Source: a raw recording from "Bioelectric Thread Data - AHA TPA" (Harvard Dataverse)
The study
Fibrin threads seeded with human iPSC-derived cardiomyocytes (WTC-GCaMP6f line) are meant to carry excitation between pieces of heart tissue. The collection was made to test them in vitro, as sutures in a perfused rat heart, and under different fabrication conditions.

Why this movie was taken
It is one of several repeated, non-independent trials on a single preparation at day 2 of coupling: two linear engineered heart tissues (upright bars) bridged by a thread (crossbar). Here the mould was rotated and the tissue not paced in earlier trials is stimulated (inferred, not recorded, to be at left). Trigger: 4 pulses, at about 0.29, 2.29, 4.29 and 6.29 s (0.5 Hz); a pulse does not imply a response. Left panel: raw fluorescence of the voltage dye di-4-ANEPPS, grey. Right panel: -dF/F, 0-5%, black-purple-orange-pale yellow, bright = depolarised, against a 2 s running baseline, lightly smoothed, damped in dim areas. 409 frames of 20 ms (each averaged from 1 ms frames), 0-8.18 s, the whole recording; 100x100-pixel camera, enlarged 3x; no spatial scale. Fast delays are blurred by averaging. Motion is uncorrected, so edge flicker may be movement; glow beside tissue may be scattered light. Use of a contraction blocker is not recorded.

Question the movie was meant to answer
When one tissue is paced, which of the two tissues and the thread depolarise, when, and in what relation to the pulses?

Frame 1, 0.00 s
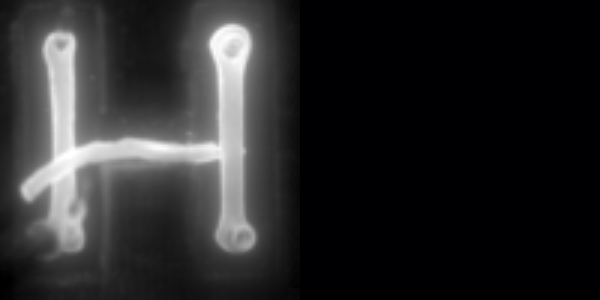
Two engineered strips of human iPSC-derived cardiomyocytes lie parallel, joined by a fibrin thread seeded with the same kind of cell. The strips end in loops, probably where the tissue has compacted around anchoring posts. The thread crosses the left strip, with a free end beyond it, and meets the right strip partway along its length.

In heart muscle generally, a stimulus opens sodium channels, and gap junctions pass the depolarising current to neighbouring cells; calcium current then sustains the plateau until potassium currents repolarise the membrane. Fibrin itself cannot do this, so the thread can relay an impulse only if its own myocytes form a continuous chain and couple at both junctions. Two days of contact may or may not suffice, and a small thread may also struggle to drive a larger strip, which draws off its current. Pacing one strip, inferred to be the left, tests that route.

The preparation now shows no detectable depolarisation: strips and thread are dark in the -dF/F map, as expected for quiescent tissue about 0.29 s before the first pulse. The bright di-4-ANEPPS staining shows where dye has been taken up, but neither excitability nor coupling; contact seen here is only anatomical.

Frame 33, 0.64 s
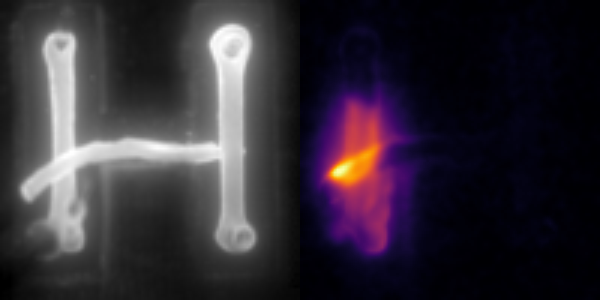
The left strip has fired, and an excitation wave is climbing it from just above the lower loop. The tissue is still silent at 0.32 s, just after the pulse, lights up there by 0.40 s and in the loop itself by 0.42 s, reaches the thread's lower border by about 0.46 s, emerges beyond the thread by about 0.56 s and is well past it by 0.64 s. Its upper end remains dark. This order supports the left strip as the paced one, with the electrode probably near the lower loop. Gap-junction current presumably recruits each next group of myocytes, while the lower cells stay depolarised behind the front, consistent with a plateau.

At the crossing, the thread now gives the strongest signal, including a portion just outside the strip toward the free end. It fires by about 0.60 s, after strip cells on both sides of it, so its myocytes have probably been excited through contact, although contraction moving the thread could inflate this signal. The bridging span shows only faint edge signal, possibly motion or scattered light, and the right strip shows no clear depolarisation. Transfer across the bridge is therefore not yet shown.

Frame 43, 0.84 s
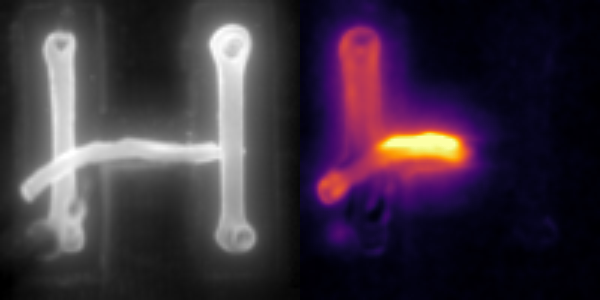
The thread is now conducting: excitation has left the strip and travelled about two-thirds of the bridging span, so its myocytes form a working chain that far. The depolarised front emerges from the crossing around 0.68 s and advances steadily, at roughly the pace of the wave in the left strip. Simple contraction or scattered light would not readily produce such an orderly front, so coupling at the left junction is well supported. The other branch reaches the thread's free end by about 0.70 s.

The left strip's wave reaches its upper loop by about 0.78 s, while the lower strip loses its signal, followed by the region around the crossing and the free-end branch. Recovery in activation order suggests repolarisation by potassium currents, although dark patches near the lower loop probably include motion. The thread's larger -dF/F need not mean a larger voltage change; dye distribution and background also matter.

The right strip remains silent, and its junction is untested until the front arrives.

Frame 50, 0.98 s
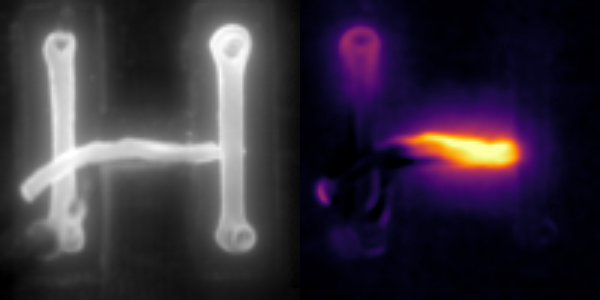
The impulse has crossed the whole bridging span and reached the right strip's near edge, so the thread's myocytes form a conducting chain between the two tissues. The front advances steadily until about 0.94 s, then barely moves to 0.98 s, ending where the thread meets the strip. The strip itself remains dark, and the faint halo at its border is probably scattered light from the thread.

This stop could be a short junctional delay or the beginning of block. If the thread is coupled here, its few myocytes must charge many resting strip cells at once, and that load typically delays or defeats transmission. Sparse gap junctions after two days would have the same effect. The thread's end is still depolarised, so current may still be supplied.

Behind the front, the signal withdraws along the bridge from the left junction, and the left strip fades upward until only its upper part glows weakly. This extends the repolarisation sequence, though the dark patches around the crossing probably include contraction.

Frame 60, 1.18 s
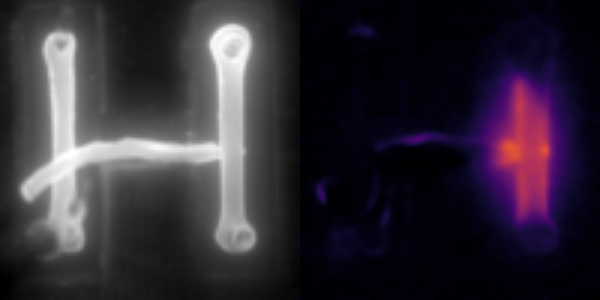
The right strip has fired, so the first pulse has crossed both junctions and the halt at 0.98 s was a delay rather than block. Strip cells beside the thread's entry begin to fire at about 1.04-1.05 s, roughly 0.08 s after the thread's visible end, and are clearly depolarised by 1.08 s. A small spot on the strip's far side lights at the same moment, about 0.1 s before the far-edge cells around it. A dye-stained nub lies exactly there, so the spot is probably the thread's tip emerging beyond the strip. The impulse reached it at about the speed it had on the last stretch of bridge, which suggests that conduction continued along the hidden thread while the strip waited. Current loading and sparse coupling remain the likely reasons for that wait.

From the junction, excitation spreads both up and down, nearing the lower loop by 1.18 s while the upper loop stays dark. This origin favours drive by the thread over direct stimulation or a spontaneous beat starting elsewhere. The strip's own myocytes presumably regenerate the impulse.

Meanwhile the bridge repolarises toward the right junction, where the thread's last segment remains depolarised, and the left strip has almost fully recovered.

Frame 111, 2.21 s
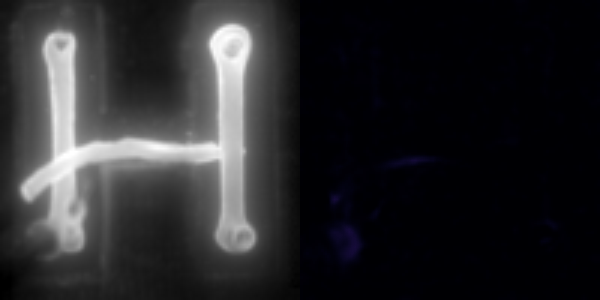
The right strip has completed its action potential, and the whole preparation is at rest again before the second pulse. Excitation fills both loops by 1.36 s, while recovery has already begun where the thread joins. The loops hold signal longest, still glowing at 1.52 s and almost dark by 1.68 s. The cells thus repolarise in roughly the order they fired, presumably as potassium currents end each plateau. At the junction, depolarisation lasts about 0.3-0.4 s.

The thread's last segment is dark by 1.36 s, while neighbouring strip cells remain partly depolarised, yet no wave returns along the bridge. Its myocytes were probably refractory, or received too little current, so the beat ends without an echo.

No spontaneous beat appears in the following half second. The faint signal near the left strip's lower loop and along the thread's edge grows slowly without spreading and precedes the pulse, so relaxation movement or baseline drift is likelier than firing.

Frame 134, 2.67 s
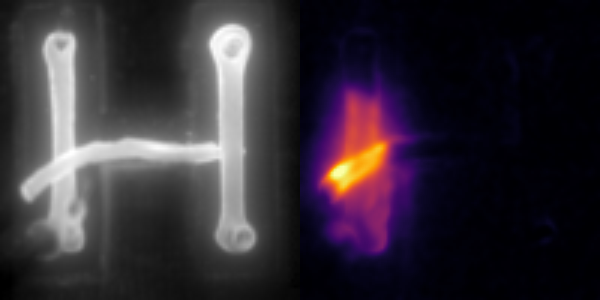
The left strip has answered the second pulse, so its sodium channels have presumably recovered during the 2 s rest. It is almost silent when stimulated at 2.29 s, has only a trace of signal at 2.37 s, and is clearly depolarised just above the lower loop by 2.45 s. The faint glow present before the pulse did not grow into a wave of its own, which supports reading it as drift or movement. Origin and timing resemble the first beat, consistent with pacing from the same site.

This beat also suggests who drives whom at the crossing. At 2.59 s strip cells both below and beyond the thread have fired, while much of the overlying thread remains a dim band; by 2.67 s it is strongly depolarised, brightest toward its free-end branch. The strip therefore probably excites the thread after a short junctional delay, although movement could exaggerate the gap.

Fading near the lower loop may be early repolarisation. The strip's upper end, most of the bridge and the right strip have not fired, so transfer of this beat is still open.

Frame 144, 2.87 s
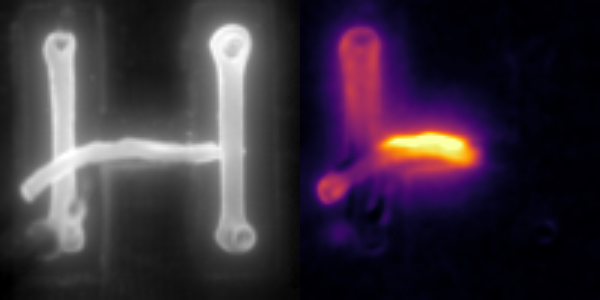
The thread is relaying the second beat as it did the first. Excitation emerges from the left junction by about 2.71 s and moves steadily to roughly 70% of the bridging span, at about the same pace as the wave climbing the left strip, which reaches its upper loop by about 2.8 s. Relative to the pulse, the thread's progress nearly matches beat one, so its myocytes recovered within 2 s and still form a reliable chain.

The thin streak that runs ahead along the thread's edge is probably movement: it stays faint, borders a dark band and is overtaken by the real front.

The lower strip has recovered and the thread over the crossing is fading, presumably as potassium currents repolarise these earlier-firing cells, with dark patches there suggesting contraction. The thread's free end holds its signal longer, consistent with later activation. The right strip is silent, as expected before the front arrives, so its junction remains untested on this beat.

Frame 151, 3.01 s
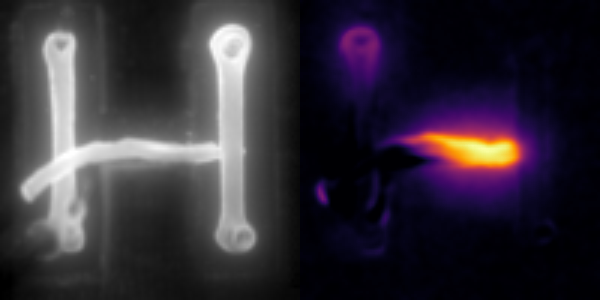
The second impulse has crossed the bridge and is paused at the right junction, where the first beat also hesitated. Excitation advances steadily along the thread until about 2.93 s, slows over the last stretch, reaches the right strip's near edge by about 2.99 s and makes no further progress by 3.01 s. The strip is still dark, and no spot has yet appeared on its far side.

A halt at the same place, at nearly the same time after the pulse, suggests a fixed feature of this junction, such as the strip's current load, sparse gap junctions or a hidden stretch of thread, rather than a chance failure. The thread's last segment remains strongly depolarised, so it can probably keep supplying current.

Meanwhile the thread repolarises from the left junction, shortening its excited segment from behind. The dark wedge along its lower edge probably reflects contraction, as may the remaining rim at the free end. The left strip has recovered except near its upper loop, its last part to fire.

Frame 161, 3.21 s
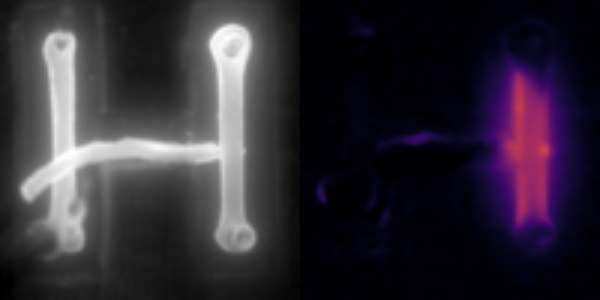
The right strip has fired again, so both pulses so far have reached it across the thread, with nearly the same latency of about 0.8 s. The far-side spot lights by 3.05 s, together with the first strip cells beside the thread's entry, which are clearly depolarised by 3.11 s; the far-edge cells around the spot follow about 0.1 s after it. The repeat supports the thread's tip crossing the strip and emerging there, although the strip's main wave still starts at the near edge.

From there, excitation spreads up and down and across the strip. Cells along the near edge lead those along the far edge, especially upward, giving an oblique front. By 3.21 s it nears the lower loop, while the upper loop is still unexcited.

The thread's last segment stays depolarised until the strip fires, then repolarises down to a remnant at the junction. Its plateau thus outlasts the roughly 0.08 s delay, probably giving its few myocytes time to charge the larger strip; a much shorter plateau might have failed. The left strip has recovered, and no wave returns along the bridge.

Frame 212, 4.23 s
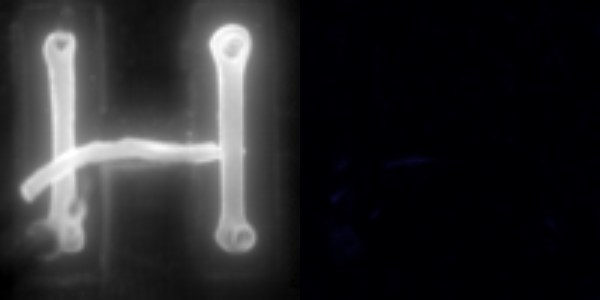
The right strip has finished its second action potential, and the preparation is again at rest just before the third pulse. Both loops are depolarised by 3.37 s, while recovery has already begun at the thread junction, first along the near edge where the strip was excited first. By 3.55 s only the loops hold signal, the upper more strongly, which fits its later activation; by 3.73 s both are almost dark. Potassium currents presumably end each plateau in roughly firing order. The brighter near edge above the junction at 3.37 s breaks that order and may be contraction shifting the strip's border.

Again no wave returns through the thread, and no tissue fires on its own. Activity thus lasts about 1.4 s after the pulse, although each region is depolarised for much less, leaving ample recovery time at 0.5 Hz. The faint traces returning along the thread and near the left strip's lower loop do not spread, as before the second pulse, so drift or movement remains likelier.

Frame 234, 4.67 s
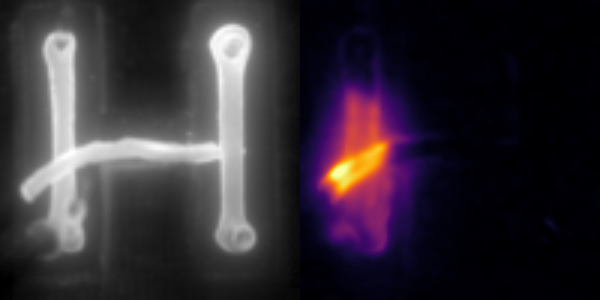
The left strip has captured the third pulse, so stimulation at 0.5 Hz still finds its myocytes recovered and excitable. It shows only a trace of signal at 4.37 s, is clearly depolarised above the lower loop by 4.45 s, and by 4.67 s the wave is about halfway from the crossing to the upper loop. Relative to the pulse, this nearly matches the second beat, with no sign of slowing.

The crossing repeats its order too: at 4.59 s strip cells on both sides have fired while much of the thread remains a dim band, but by 4.67 s the thread there is strongly depolarised. The repeat strengthens the idea that the strip drives the thread, and that its wave continues beneath without needing it.

Faint outlines along the strip's upper edges and loop precede the wave; probably the contracting lower cells are already tugging on the resting end. The bridge beyond its first stretch and the right strip have not fired, so transfer of this beat remains open.

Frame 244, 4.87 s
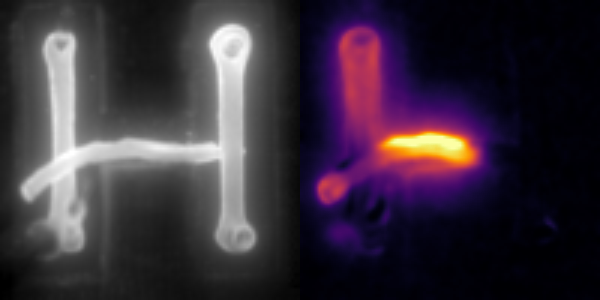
The thread is relaying the third beat, so its myocytes have again recovered and couple to the left strip. Excitation leaves the left junction by about 4.71 s and advances without a pause to roughly 70% of the bridging span. That is the position reached at the same time after the second pulse, so conduction shows no progressive slowing at 0.5 Hz. The left strip's wave reaches its upper loop by about 4.8 s, at a similar pace to the thread's.

The lower strip loses its signal first, then the thread over the crossing, while the bridge and free end stay depolarised. The free-end branch fired about 0.05 s after the crossing, as the impulse ran outward along the thread, so later activation probably explains most of its longer signal. Dark patches beside the crossing suggest contraction adds to the difference. The right strip remains silent, its junction not yet reached.

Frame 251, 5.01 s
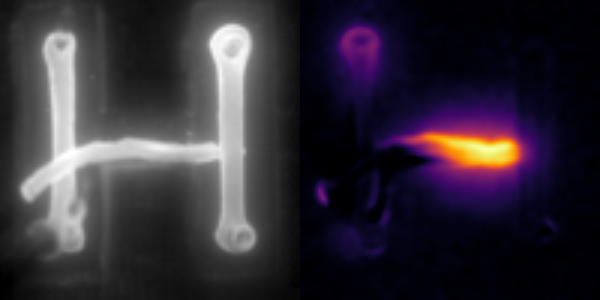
The third impulse has crossed the bridge and paused at the right junction, about 0.7 s after the pulse, as on the second beat. Excitation slows only slightly over the last stretch, by about a fifth, reaches the strip's near edge by about 4.99 s and is no further on at 5.01 s. A similar dip in speed occurs near the middle of the bridge, so the slowing need not mean that myocytes at the end are losing current into resting strip cells; small differences in cell density or alignment along the thread could do the same. The right strip remains silent, with no spot on its far side, and the weak glow along its near edge is probably scattered light. This beat's transfer is therefore still open.

Behind the front, the thread repolarises from the left junction, so its excited segment shortens while the front waits. The deepening dark wedge on its lower edge, and the free end's shrinkage to a rim, suggest contraction adds to the fading. The left strip's signal has retreated to its upper end, continuing recovery in firing order.

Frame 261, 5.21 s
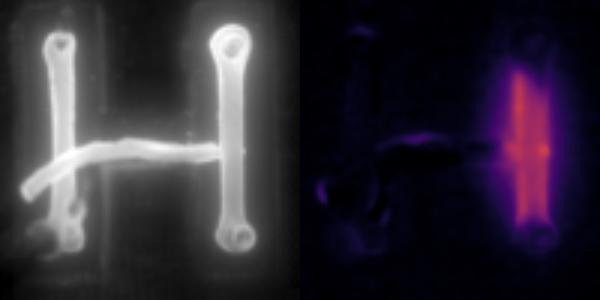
The right strip has fired for the third time, so every pulse so far has crossed the thread, again about 0.8 s after the stimulus. The junction shows neither fatigue nor a lengthening delay at 0.5 Hz, as expected if its myocytes recover fully between beats.

The far-side spot and the strip cells beside the thread's entry begin firing together, at about 5.05 s, and the near edge is clearly depolarised by 5.11 s. Upward, the near edge again leads, giving an oblique front. Downward, both edges run slightly ahead of the middle by 5.15-5.17 s. The thread's emerging tip may therefore help excite the far edge as a second source, although those cells fire about 0.1 s after the spot, and uneven thickness or fibre alignment could shape the front too. By 5.21 s the wave nears the lower loop; the upper is unexcited.

The thread's last segment shrinks toward the junction and is largely dark by 5.21 s. Its end stays depolarised for roughly 0.15 s after the neighbouring strip cells begin to fire, so the plateau leaves a margin about twice as long as the delay it has to bridge. The left strip has recovered.

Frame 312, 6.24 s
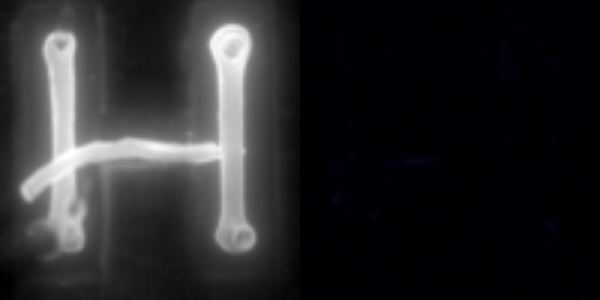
The right strip has completed its third action potential, leaving the whole preparation at rest just before the fourth pulse. Recovery repeats the earlier pattern: by 5.37 s both loops are depolarised while near-edge cells at the thread junction have already lost their signal, and far-edge cells there retain a little. By 5.55 s the signal is largely confined to the loops, stronger in the upper one, and by 5.73 s it is almost gone. Action potential duration therefore shows no obvious change over three beats, suggesting that repolarising currents are steady at 0.5 Hz.

A faint glow along the thread's lower border at the right junction at 5.55 s, beside a dark patch above, does not travel and is probably relaxation movement, so again there is no echo.

Neither strip fires on its own before 6.24 s. Many iPSC-derived cardiomyocytes beat spontaneously, but here the right strip has fired only after an impulse arrived through the thread, strengthening the case that the thread drives it.

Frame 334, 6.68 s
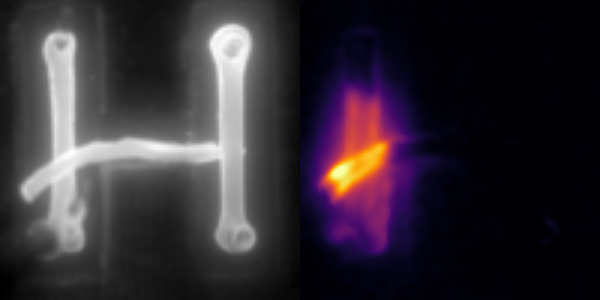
The left strip has answered the fourth and last pulse, so every stimulus at 0.5 Hz has captured it. It is silent at 6.32 s, shows a trace at 6.38 s and is clearly depolarised from the lower loop upward by 6.46 s. A single myocyte's sodium upstroke takes only milliseconds, so this roughly 0.1 s lag probably reflects slow recruitment of cells around the electrode, or early conduction hidden in the obscured tissue beside the loop.

The crossing keeps its order. Strip cells reach the thread's lower border by about 6.48 s and have fired beyond it by about 6.58 s, when the thread remains mostly dim. The thread then lights from its upper margin, next to those strip cells, by 6.60 s and across its width by 6.68 s, so the cells beyond the thread may be the ones that drive it, although a dark patch near the free end indicates movement too.

Lower strip cells are already losing signal. The upper loop, most of the bridge and the right strip have not fired, so this beat's transfer is open.

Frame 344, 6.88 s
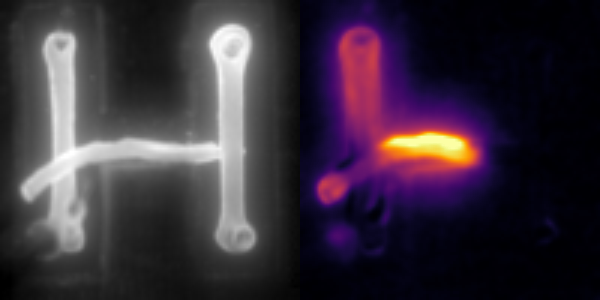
The thread has picked up the fourth beat from the left strip, so this junction has passed on every impulse at 0.5 Hz. Excitation emerges onto the bridge by 6.72 s and covers about 70% of the span by 6.88 s, at an average speed about a tenth below that of the wave climbing the strip, which reaches the upper loop by about 6.8 s. The near match suggests that the thread's myocytes are about as well connected end to end as the strip's. The position again agrees with earlier beats, so the thread shows no sign of slowing.

The thread over the crossing has almost lost its signal by 6.88 s, about 0.2-0.25 s after firing, while the free end still glows. The free end fired about 0.05 s later, and on earlier beats its signal lasted nearly as long as the crossing's, so it is probably just further behind in the same action potential. Dark patches beside the crossing mean contraction may exaggerate the difference.

The right strip remains unexcited, so this beat's transfer is still open.

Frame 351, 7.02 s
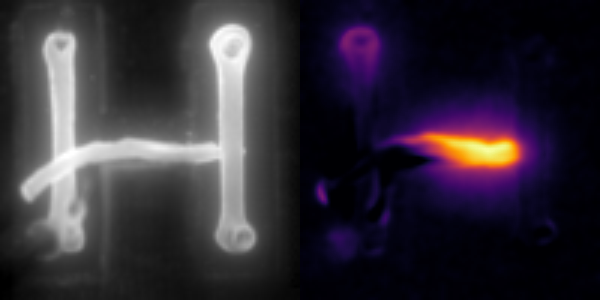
The fourth impulse has crossed the bridge and now waits at the right junction, as all three before it did. Excitation moves steadily to about 6.94 s, reaches the strip's near edge by 6.98-7.00 s and gains nothing by 7.02 s. The right strip is silent and its far-side spot has not appeared, so this transfer is still open.

While the front waits, the thread repolarises from the left junction, leaving roughly the right half of the span strongly depolarised. The recently fired myocytes behind are probably still refractory, which would favour one-way travel, while the last segment keeps supplying current.

The fading thread keeps a narrow bright upper margin above a dark lower wedge. This pairing suggests that it shifts slightly toward the strips' lower ends, perhaps as its contracting myocytes flatten its arch, so its recovery time cannot be read cleanly here. The left strip's remaining signal has retreated to its upper end, as on earlier beats.

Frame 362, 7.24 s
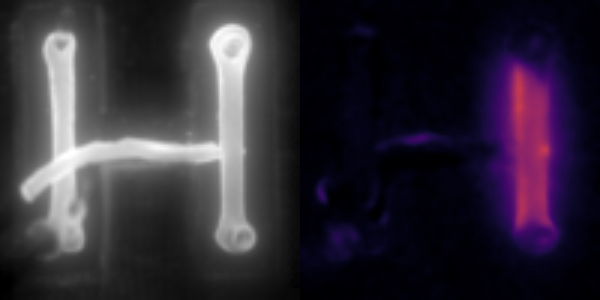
The right strip has fired for the fourth time, so all four pulses have crossed both junctions, each reaching it about 0.8 s after the stimulus. The far-side spot and the strip cells beside the thread's entry again start within about a frame of each other, at 7.04-7.06 s, with strip signal clear at the near edge by 7.10 s. Excitation then spreads both ways, the near edge leading upward and both edges slightly leading downward. By 7.24 s it is entering the lower loop, while the upper loop remains unexcited.

The thread's last segment shrinks into the junction and is dark by 7.24 s, yet the far-side spot still glows. That fits the spot being the thread's later-firing tip, although depolarised strip cells could also be sustaining it. The last segment itself recovers about 0.26 s after firing, much as the rest of the bridge does, while the strip beside it, which fired about 0.08 s later, is only beginning to repolarise. The mismatch thus largely follows firing order and says little about how strongly the two are coupled; contraction may darken the thread too.

The left strip has almost completely recovered.

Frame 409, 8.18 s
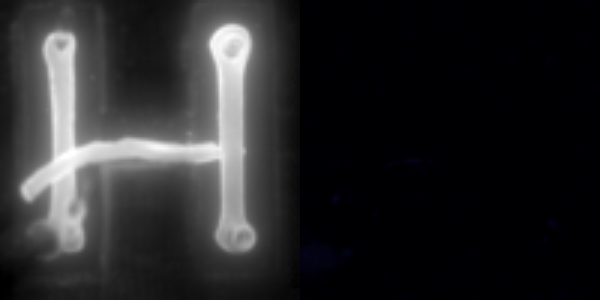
The right strip has repolarised from its fourth beat, and the recording ends with the whole preparation at rest. By 7.40 s both loops are depolarised while near-edge cells at the thread junction have recovered and far-edge cells hold a little signal. By 7.56 s mainly the loops remain lit, the upper more strongly, and by 7.70 s both are almost dark, as on earlier beats. No wave re-enters the thread, and neither strip fires spontaneously before 8.18 s.

The glow beside the left strip's lower loop outlasts that strip's action potential and fades without spreading, so movement or drift remains likelier than firing.

Each of the four pulses was thus followed by the same sequence: left strip, thread, then right strip about 0.8 s after the stimulus. That is strong evidence for thread-mediated 1:1 conduction at 0.5 Hz in this preparation. Faster pacing was not tested here, nor was cutting the thread, which would check the route directly.

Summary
Two strips of iPSC-derived cardiomyocytes and the seeded fibrin thread between them behaved as one excitable pathway. The preparation rested until each pulse, then repeated one sequence. The left strip was clearly depolarised just above and in its lower loop by 0.42, 2.45, 4.45 and 6.46 s, and its wave climbed to the upper loop. At the crossing the thread fired after the strip, then carried excitation along the bridge, reaching the right strip at about 0.97, 2.97, 4.97 and 6.98 s. After a wait of roughly 0.08 s, right-strip cells beside the thread began to fire at about 1.05, 3.05, 5.05 and 7.05 s, and excitation spread to both loops.

Gap-junction current presumably recruited successive cells, and potassium currents then ended each plateau, roughly in firing order. The right strip was almost dark by 1.68, 3.73, 5.73 and 7.70 s. No echo or spontaneous beat appeared, and the timing of the four beats agreed to well within a frame.

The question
Both strips and the thread depolarised after all four pulses, always in the order left strip, thread, right strip. The left strip showed clear signal about 0.15 s after each pulse, the bridge was crossed by about 0.7 s, and the right strip began to fire at about 0.75 s.

The movie answers this clearly for 0.5 Hz pacing. The frames at 0.64, 0.84, 0.98 and 1.18 s show the sequence, repeated at 2.67-3.21, 4.67-5.21 and 6.68-7.24 s; those at 2.21, 4.23, 6.24 and 8.18 s show rest between or after beats. The left origin supports the inferred pacing site. The route through the thread is strongly supported but was not tested by cutting it.

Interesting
1. Each impulse waited about 0.08 s at the right junction before strip cells beside the thread fired. A far-side spot, where a stained nub protrudes, fired at the same moment, as if the impulse had run on through the hidden thread to its tip at nearly its bridge speed. The delay is well supported; its cause is uncertain. The strip's current load (small sources feeding larger tissue are prone to block, PMC4217357) or sparse gap junctions could contribute. Unaveraged 1 ms frames, connexin-43 staining and optical sections would help separate them.

2. No wave returned along the thread, probably because its myocytes were still refractory. The direction is not fixed in the preparation: in companion recordings made before the mould was turned, beats crossed the thread the other way, both when the other strip was paced at 0.5 Hz and when unpaced beats arose in that strip, which is probably the right one here. Its silence between pulses in this run is therefore notable. Premature stimuli to each strip would show how long the thread stays refractory and whether either junction can block.

3. At the left crossing, strip cells on both sides fired before the overlying thread, which then lit from the margin facing the cells beyond it. The strip probably drives the thread. The thread's signal lasted about 0.25 s along its length against about 0.3 s in the strips, and its free end recovered late mainly because it fired late. The order is fairly secure; the shorter thread action potential is tentative, because contraction was present. Ratiometric voltage imaging with a contraction blocker would test it.

